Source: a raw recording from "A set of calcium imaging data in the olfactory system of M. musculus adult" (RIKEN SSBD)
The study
Two-photon GCaMP calcium imaging in living adult mice, at several stages of the olfactory system, comparing activity during nasal airflow and during odors at several dilutions.

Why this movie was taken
It is one of a series with benzaldehyde/ethyl hexanoate mixtures, recorded under periodic or continuous airflow. Here the mixture is 'EHXbz' 1:10000 (name and dilution read from the file label; proportions unknown) with continuous airflow in place of sniff pulses (also from the label); the odor itself may be pulsed. The target is olfactory bulb mitral/tufted cells, inferred to be their dendrites in glomeruli; GCaMP variant not recorded. Both panels show the same 509 x 24 µm strip. Top: fluorescence in gray. Bottom: dF/F against the mean of 41-46 s; black no change, red to yellow to white increase, blue to cyan decrease. Frames are 0.106 s apart, each the mean of 3 scans, covering 41.0 to 60.8 s of a 315 s recording. Stimulus times are not recorded; the first of six presentations is inferred to start at about 48 s. No motion or bleaching correction; blur hides fine detail.

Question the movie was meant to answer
Does fluorescence change along the strip around the presumed odor time under continuous airflow, and if so where, when and in which direction?

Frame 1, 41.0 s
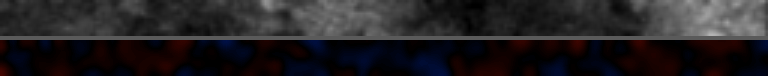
Mitral and tufted cells are the output neurons of the olfactory bulb, and the calcium reporter GCaMP is probably showing their apical dendritic tufts inside glomeruli. From other work, sensory neurons expressing the same odorant receptor converge on a glomerulus and release glutamate onto these tufts. Depolarization and spikes then admit calcium, while periglomerular and granule cells feed back inhibition, so an odor can excite some glomeruli and suppress others. Airflow matters as well: sniffing delivers odor in pulses, and many sensory neurons also respond to the mechanical push of air, so output cells often follow the breathing rhythm. Steady flow removes that rhythm, and the experiment asks what a dilute benzaldehyde/ethyl hexanoate mixture adds.

The tissue now appears to be at rest under air alone, some seconds before the inferred odor. Two broad stretches of neuropil, one near mid-strip and one at an end, fluoresce more strongly than the tissue between them, probably because they hold more labelled dendrite; resting brightness alone does not show that they are more active. Calcium signal lies close to its baseline mean, with faint rises and dips in small patches that fit detection noise or weak spontaneous activity. No glomerulus-sized region stands out as responding.

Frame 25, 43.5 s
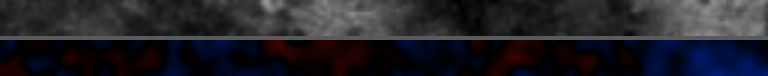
The output neurons are still in their pre-odor state, but one group of tufts is already restless. Calcium signal across the whole bright end stretch rises by about 10% at 41.2 s and again at 41.5 s, dips by about 6% at 42.2 s, recovers to about 6% above its mean at 43.2 s and dips again at 43.5 s. Neighbouring regions stay within a few percent of their means through these swings.

Tufts within one glomerulus share sensory input and are coupled to each other, so in other work their activity tends to rise and fall together. Brief shared bursts, then lulls in that drive or local inhibition, could therefore move a whole stretch at once under steady air. That is a guess, because a small change of focus could also brighten or dim densely labelled tissue. Each swing lasts only a few tenths of a second. This spontaneous range, roughly 10% either way, is what any odor response must exceed and outlast.

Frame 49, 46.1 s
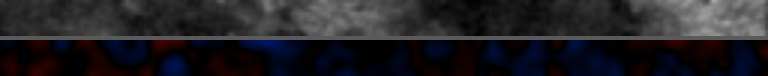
The output neurons remain in their pre-odor state under steady air, with no lasting rise or fall. The bright end stretch is again the most changeable part of the strip. Its calcium signal dips by about 11% at 43.6 s, its deepest so far, stays slightly low until 44.3 s, jumps to about 8% above its mean at 45.0 s, drops below it at 45.2 s and rises once more at 45.7-45.8 s before settling near its mean.

Because the stretch shifts as a block while its neighbours do not follow, independent detection noise is a poor explanation. Tufts sharing one glomerulus's input probably account for this, with short shared bursts lifting them together and lulls or inhibition lowering them, though a local focus shift could mimic it. The swings come before the inferred odor and keep no regular beat, so they read as spontaneous fluctuation. The mid-strip neuropil no longer holds its slight elevation, which suggests that it too was transient drift.

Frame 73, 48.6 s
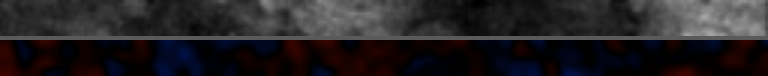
The output neurons show no odor response yet, although the inferred onset at about 48 s has just passed. The end stretch keeps fluctuating on its own: its calcium signal dips by about 9% as a block at 47.6 s and 6% at 48.1 s, then rises about 5% at 48.4 s, within the range seen under air alone. The mid-strip neuropil drifts by only a few percent, and the shallow dip that crosses most of the strip at 47.8 s is smaller still.

During the whole wait the regions hardly vary together. In companion recordings of the same strip under periodic airflow, all of them rise and fall together at every artificial sniff, about every 0.6 s. Steady flow has evidently removed that shared air-driven beat, and what is left looks like local spontaneous activity.

The silence is not yet informative: odor must reach the epithelium, dissolve in mucus and drive receptor neurons before calcium builds up, and the true onset is uncertain.

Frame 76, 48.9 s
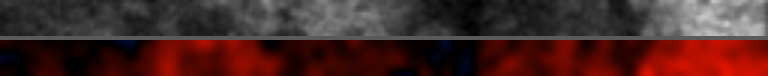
The output neurons now show their first rise clearly larger than the pre-odor swings, probably the start of the odor response. Between 48.8 and 48.9 s, calcium signal jumps by about 22% across the bright end stretch, twice its largest pre-odor swing. It rises by 10-15% in the dim neuropil beside it and in a second zone of dimmer neuropil on the far side of the mid-strip neuropil. The mid-strip neuropil rises only weakly, and the opposite end stays near its mean.

Such unequal recruitment fits glomeruli whose receptors differ in sensitivity to the mixture, or whose input arrives at different times. A rise within about 0.1 s suggests many tufts depolarizing together, perhaps as an inhalation or odor front reaches the epithelium.

Just before, at 48.8 s, the end stretch and the dim neuropil beside it dip together, no further than in earlier spontaneous dips. Brief inhibition or a focus change could do this. The tissue does not slide sideways measurably, so lateral movement cannot explain the jump. The rise spans only one frame so far, so whether it lasts will be the test.

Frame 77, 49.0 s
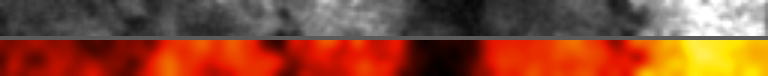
The output neurons are now responding as a population: the rise seen one frame ago persists and grows steeply, as expected if odor-driven receptor input is depolarizing many tufts at once. Calcium signal climbs furthest in the bright end stretch, where raw fluorescence also brightens clearly, and strongly in the dim neuropil beside it and the responsive zone beyond mid-strip. The mid-strip neuropil now joins, so its weak signal at 48.9 s reflected a later or slower start rather than insensitivity. The opposite end of the strip rises least among the responding regions.

From other work, strongly driven glomeruli tend to fire earlier and harder. Here the end stretch is the largest responder but not the earliest, since the dim neuropil and the zone beyond mid-strip start with it. Input latency and response size may therefore be set partly separately. Only the dark gap beside the mid-strip neuropil stays near its mean; it probably holds few labelled dendrites, perhaps a vessel or a boundary between glomeruli. Growth across such differently labelled regions makes movement a weaker explanation, though it cannot prove that odor rather than an air-driven burst is the cause.

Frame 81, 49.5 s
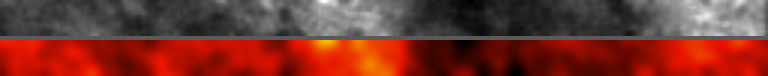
The output neurons pass through their peak and begin to quiet, each region on its own schedule. The bright end stretch, the dim neuropil beside it and the zone beyond mid-strip peak together at about 49.15 s. The mid-strip neuropil and the opposite end crest one frame later, at about 49.25 s, so the opposite end's low signal at 49.0 s was partly delay. By 49.5 s the end stretch and dim neuropil have fallen to under a third of their peaks. The mid-strip neuropil keeps about 60% of its peak and is now the most active region, and the zone beyond it keeps over half.

Different latencies are what receptor affinity or odor arrival would produce, and in other work onset latency is largely a property of the glomerulus, spread over about 150 ms (PMC6397951). Early onset does not fix the decay, because the zone started early but falls slowly. Nor does lateness mean weakness, since mid-strip peaks higher than the zone. The steep fall suggests that excitation dropped abruptly, perhaps helped by periglomerular and granule cell inhibition. Because the regions peak and fall at different times, uniform tissue movement explains the sequence poorly. The burst's brevity under steady airflow fits a short odor pulse or a single respiratory-like volley, and only recurrence would help separate them.

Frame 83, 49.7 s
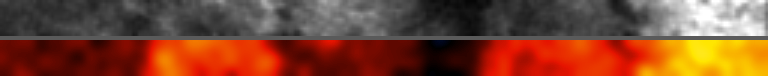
A second volley is now starting in the output neurons, and the regions that led the first one lead again. Calcium signal in the bright end stretch turns upward by 49.6 s and climbs steeply by 49.7 s, with raw fluorescence brightening too. The dim neuropil beside it and the zone beyond mid-strip rise as well, while the mid-strip neuropil and the opposite end keep falling toward their means.

This recurrence, about 0.63 s after the first onset, weakens the single-pulse reading of the last note. It fits odor-sensitive input arriving rhythmically. Breathing could still gate odor access despite steady airflow, but the tufts showed no such beat under air alone, so pulsed odor delivery or bursting within the bulb is at least as likely. The repeated order suggests stable differences in latency between glomeruli.

The zone beyond mid-strip and the dim neuropil have sharp edges and span roughly 85-105 µm. Mouse glomeruli have a median effective diameter of about 78 µm (PMC12686850), so each could be one large glomerulus or parts of two. Opposite changes in neighbouring regions argue against uniform movement.

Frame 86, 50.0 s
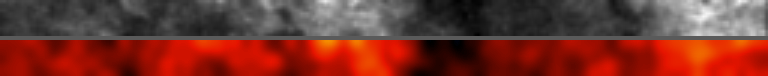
The output neurons complete a second volley in the same order as the first, early regions cresting and then handing over to late ones. Calcium signal in the bright end stretch and the dim neuropil beside it peaks at about 49.8 s. The mid-strip neuropil starts rising only then and crests at 49.9 s, when the opposite end also rises. By 50.0 s the end stretch and dim neuropil have dropped to about half or less of their peaks, while mid-strip stays raised. The dark gap again rises by only a few percent.

The lag of the late regions, about 0.1 s in the first volley and nearer 0.2 s in this one, supports stable timing differences between glomeruli, probably set by receptor affinity, odor arrival or local inhibition. Peaks 0.63 s apart correspond to about 1.6 Hz. Companion recordings of this strip under periodic airflow, one artificial sniff every 0.6 s, give two volleys with the same spacing and order, which hints that odor delivery here shared that timing; no respiration or flow trace confirms it.

The second volley is weaker than the first at mid-strip and the opposite end but nearly as strong in the zone beyond mid-strip, so late regions may adapt more or still be inhibited from the first.

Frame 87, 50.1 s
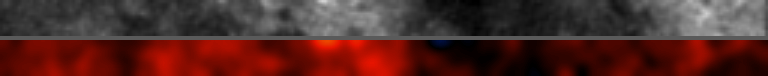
The output neurons are quieting after the second volley, and the late-responding mid-strip tufts are again the last to let go. Calcium signal in the bright end stretch falls from about a third above its mean to about a tenth above it in 0.1 s, and the dim neuropil beside it is nearly back to its mean. The mid-strip neuropil and the zone beyond it also decline but stay moderately raised, as after the first volley.

The end stretch falls fairly evenly to about a third of its value one frame earlier, while a small strip between it and the dim neuropil keeps over half. That strip may therefore belong to a different glomerulus.

Withdrawn receptor input, perhaps with local inhibition, could stop calcium entry this abruptly. GCaMP is not necessarily too slow to follow: GCaMP6f releases calcium with a half-time near 60 ms at body temperature in vitro (PMC5138832), and in companion recordings the same stretch falls equally fast after its second volley. A focus shift is therefore not needed to explain the drop, though it cannot be excluded. The dark gap, still slightly above its mean overall, shows no inhibition.

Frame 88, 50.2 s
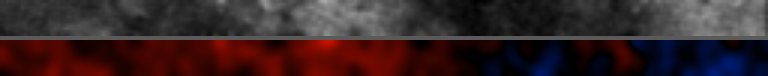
The output neurons finish quieting after the second volley, and those on the bright-end side are first to reach or pass below their pre-odor level. Calcium signal in the bright end stretch goes from about a tenth above its mean to slightly below it, and the dim neuropil beside it settles at its mean with patchy dips. The mid-strip neuropil, the zone beyond it and the opposite end also decline but remain roughly 10% above their means, so their tufts still hold residual calcium. The zone led both volleys with the end stretch yet has not dipped, so early onset alone does not predict an early undershoot.

Reduced receptor drive or feedback inhibition outlasting the volley could lower tonic firing and produce such an undershoot. So far the dip, about 4%, is within the range seen under air alone, so spontaneous fluctuation or a focus shift remains possible. A small strip bordering the dim neuropil stays raised, supporting more than one compartment there.

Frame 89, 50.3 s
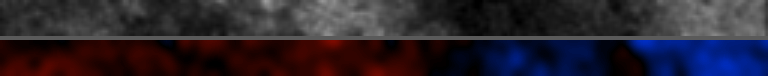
The output neurons at one side of the strip sink further below their pre-odor level, while those from mid-strip to the opposite end keep quieting from above theirs. Calcium signal in the bright end stretch drops from a slight to a clear dip of about 12%, and the dim neuropil beside it now falls by about 6% as a more continuous block. The small compartment between them loses its rise and sits near its mean.

Both dips now reach or exceed the deepest spontaneous ones, which makes them harder to dismiss as drift. Reduced receptor input, or granule and periglomerular inhibition, may be silencing tonic firing and letting resting calcium fall. The zone beyond mid-strip, which also led both volleys, is still slightly raised, so the undershoot does not simply follow the order of onset. Because all the dipping tissue lies on one side, a tilt or focus shift remains plausible, although the tissue does not slide sideways.

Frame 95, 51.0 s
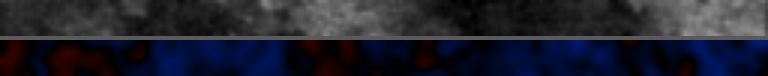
The output neurons have moved from excitation into a suppressed phase, and no third volley arrives. The second volley followed the first by 0.63 s, so another peak was due near 50.4 s. Instead, calcium signal in the bright end stretch sinks to about 16% below its mean at 50.5-50.6 s, well beyond its pre-odor dips, and recovers most of the way between 50.7 and 51.0 s, while the dim neuropil beside it stays about 6% low. Odor drive has probably ended: companion recordings under periodic airflow also give only two volleys, though the sniffs continue.

The zone beyond mid-strip also falls below its mean from about 50.7 s and is a sharp-edged, glomerulus-sized dip by 51.0 s. The early-starting regions thus undershoot on different schedules, while mid-strip and the opposite end settle at or just above their means. The same three regions undershoot in the companion recordings, so a chance tilt or focus shift is unlikely.

Glomerulus-specific inhibition could do this. In other work, though, suppressed calcium in mitral and tufted cells nearly always came with reduced glutamate input (PMC8059884), so weaker receptor drive after adaptation is at least as likely.

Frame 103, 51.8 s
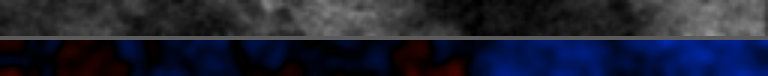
The output neurons stay in the suppressed phase, with no new volley, and each region now follows its own course. The zone beyond mid-strip holds its sharp-edged dip of about 6% until 51.5 s, then weakens by half but is still low at 51.8 s. The dim neuropil beside the bright end stretch nearly recovers at 51.6 s and then sinks to about 9% below its mean, its lowest so far. Mid-strip tufts stay near their mean, so the drop is not bulb-wide dimming or bleaching.

Reduced receptor drive after adaptation could hold down tonic, air-driven firing in the early responders, and lasting feedback inhibition would look the same.

The end stretch is less steady: calcium signal falls to about 12% below its mean at 51.3 s, partly recovers by 51.5 s and falls again by 51.7 s. It made reversals of similar size and speed under air alone, so its spontaneous activity probably continues around a lowered level. Focus shifts could add to this, and the steadier dips are better evidence of suppression.

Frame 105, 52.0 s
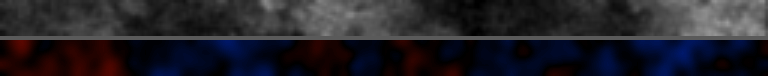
Suppression eases briefly in the output neurons on the bright-end side, with no new volley. Calcium signal in the dim neuropil weakens from a continuous dip at 51.8 s to a patchy, near-mean level by 52.0 s, so its deepening in the last note was not the start of stronger suppression. Feedback inhibition waning, or tonic air-driven receptor input recovering from adaptation, could do this, but the region has approached its mean once before and fallen back, so two tenths of a second cannot show that suppression is over.

The bright end stretch dips slightly further at 51.9 s, then returns most of the way in one frame. It reversed as quickly before the odor, so a brief spontaneous burst, or a focus shift, could be responsible, and this recovery may not last.

The opposite end rises faintly as a block up to a fairly sharp edge at 51.9 s and holds at 52.0 s. Shared glomerular drive could do this, but the rise is no larger than pre-odor swings. The zone beyond mid-strip stays patchily low.

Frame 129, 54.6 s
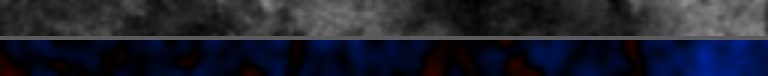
The output neurons stay quiet, with no rise close to either earlier volley, but suppression lingers in some glomeruli. Calcium signal in the zone beyond mid-strip averages about 5% below its mean until 53 s and is still as low at 53.7-53.8 s, then shrinks to 1-2% by 54.6 s. Its edges stay fairly sharp while mid-strip rises slightly, by up to 5% around 53 s, and the opposite end fluctuates about its mean. Such a regional deficit fits reduced receptor drive after adaptation, or glomerulus-specific inhibition, better than bleaching.

The dim neuropil's recovery at 52.0 s did not last: it falls again with the bright end stretch at 52.4 and 53.3 s, and both return closer to their means between these dips. In this quiet period the two vary together more than they did before the odor, so shared air-driven input or inhibition may couple them, though a focus shift on that side remains possible.

By 54.6 s weak dips also reach mid-strip and the opposite end. A change that ignores regional boundaries is more likely slow drift or movement than renewed odor-evoked suppression.

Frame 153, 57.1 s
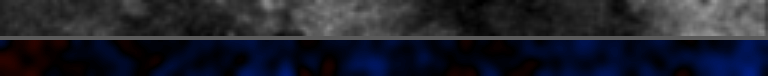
The output neurons remain quiet, with no new volley, but the zone beyond mid-strip has still not returned to its pre-odor level. After its brief near-recovery it is again low, by about 3-4%, between fairly sharp edges at 55.4 s, and stays patchily low through 56.7 s. Weak suppression has therefore lasted about six seconds. Companion recordings show the same zone low for at least as long after their volleys, so this tail is probably a real property of that region. It is probably too slow for a single bout of feedback inhibition, which leaves adapted receptor input or renewed inhibition as better guesses.

The dim neuropil rises slightly at 55.4 s and 56.2 s while the bright end stretch stays low, so the two are not tightly coupled. The end stretch keeps reversing within about 0.4 s around a level some 2-5% below its mean, as if its spontaneous fluctuations continue on a lower baseline.

By 57.1 s, faint dips cross most regions while the far part of the opposite end is slightly raised. Slow drift or bleaching could now contribute a percent or two, making the smallest deficits weak evidence of inhibition.

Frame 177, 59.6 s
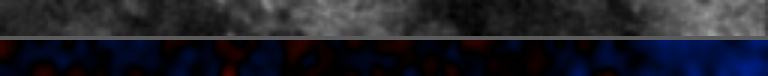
The output neurons remain quiet about ten seconds after the two volleys, and most regions drift back toward their pre-odor calcium level. The zone beyond mid-strip dips again as a block, by about 6%, at 57.4-57.5 s, then breaks into a patchy mix just below its mean by 59.6 s, so its weak suppression may finally be fading. Mid-strip tufts, faintly low at 57.5 s and until 58.7 s, are near their mean from 58.8 s. That recovery weakens my suggestion of bleaching, which would not reverse, and favours slow activity drift or movement.

The bright end stretch behaves differently. It dips by about 10% at 57.5 s, returns to its mean at 58.2-58.7 s, then falls by about 13% at 59.2 s as a sharp-edged block and is only partly recovered by 59.6 s. The neighbouring dim neuropil barely follows the last fall. Shared inhibition, or a lull in tonic input to that stretch, could respect such a boundary, but a small focus shift in densely labelled tissue could too. Because it comes so long after the volleys, and dips nearly as deep occurred before them, it is poor evidence of odor-evoked suppression.

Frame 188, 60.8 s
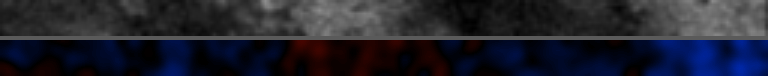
The output neurons end this window without a new volley, and their weak fluctuations remain regional. The zone beyond mid-strip dips again as a block at 59.8 s, rises to slightly above its mean by 60.6 s, then turns patchily low. Its average deficit is now only about 2%, less than half of that just after the volleys and close to slow drift, so a slowly waning suppression fits.

The bright end stretch nearly regains its mean at 59.9 s, then falls to about 13% below it at 60.4 s and again at 60.7 s; the dim neuropil joins the first fall but recovers by 60.6 s. Reduced tonic drive or inhibition could sustain this deficit, as could bleaching or a focus shift in the most densely labelled tissue. Mid-strip tufts rise together at 60.8 s, but this weak, single-frame change is within pre-odor range.

Overall, the clear response is two brief volleys 0.63 s apart just after the presumed onset, with mid-strip lagging. The early dips in the regions that led probably include true suppression, since companion recordings repeat them; the latest ones cannot be told from drift. Without stimulus times or an odor-free control, odor remains the likely, unproven cause.

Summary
Mitral and tufted cells carry the olfactory bulb's output. In other work, receptor neurons excite their glomerular tufts, while periglomerular and granule cells inhibit them; here GCaMP probably reports calcium in those tufts. From 41.0 to 48.8 s, under steady air, the tufts showed only sub-second fluctuations, up to about 10% in the bright end stretch, with no shared rhythm. At 48.9 s they began a volley that recruited nearly the whole strip by 49.0 s. The bright end stretch, the dim neuropil beside it and the zone beyond mid-strip peaked at about 49.15 s; mid-strip and the opposite end crested 0.1 s later. A second volley began at 49.6 s in the same leading regions, peaked there at 49.8 s and at mid-strip at 49.9 s, then faded by about 50.3 s. Calcium signal next fell below baseline in the early-starting regions, most clearly from 50.3 to about 52 s, with a weak tail lasting seconds. Receptor adaptation or feedback inhibition could explain this. Afterwards, until 60.8 s, no new volley came.

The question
Partly answered. Fluorescence clearly changes just after the presumed odor time: tufts along most of the strip rise twice, at 48.9-49.5 s and 49.6-50.2 s, by up to about 90% in the bright end stretch, 60% at mid-strip and 40-50% in dimmer neuropil, while the dark gap beside mid-strip changes least. These sizes are lower bounds, especially in dim tissue, because detector offset was not subtracted. The 49.0 s frame shows the broad rise, against near-baseline signal at 41.0 s; the 50.1 s frame shows mid-strip and the tissue beyond it outlasting the bright end. Decreases follow in the early-starting regions, about 16% at most in the bright end and 5-9% in the other two. Sideways movement is too small to explain them, and two companion recordings of the strip under periodic airflow repeat both the volleys and the regional dips. Late deficits, such as the bright end at 60.8 s, are less certain. The cause stays open, because stimulus times, respiration and a no-odor control are missing, and only one presentation is shown.

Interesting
1. Two volleys peaked 0.63 s apart despite the continuous airflow label, and no third followed. No such beat was present under air before or after. The companion recordings, with an artificial sniff every 0.6 s, also show exactly two volleys at this spacing. A pulsed odor delivery sharing the sniff timing would fit; breathing-gated odor access or bulb-intrinsic bursting remain possible. I am confident of the two volleys, not of their origin. Recording respiration and odor concentration at the nose would separate these.

2. Mid-strip tufts lagged the bright end, by about 0.08 s at half-rise in the first volley and 0.17 s in the second. The companion recordings show the same order and a similar widening, so confidence in the lag is fairly high, although it is only one to two frames. Glomerulus-specific latencies over about 150 ms are known from other work (PMC6397951). Receptor affinity, odor arrival or local inhibition could set it. Faster imaging across dilutions and single components, with local blockade of inhibition, would test this.

3. The zone beyond mid-strip, roughly one large glomerulus wide, sank below baseline from about 50.7 s and stayed weakly low on average for most of the next eight seconds, while mid-strip mostly settled near its mean. Both companion recordings repeat this, so confidence is moderate to high for the early dip and moderate for the tail. In other work, suppressed calcium in these cells nearly always came with reduced glutamate input (PMC8059884), which favours weakened air-driven receptor input over inhibition of the tufts alone. Imaging of receptor terminals or glutamate, with air-only trials and a calcium-insensitive reference, would help.

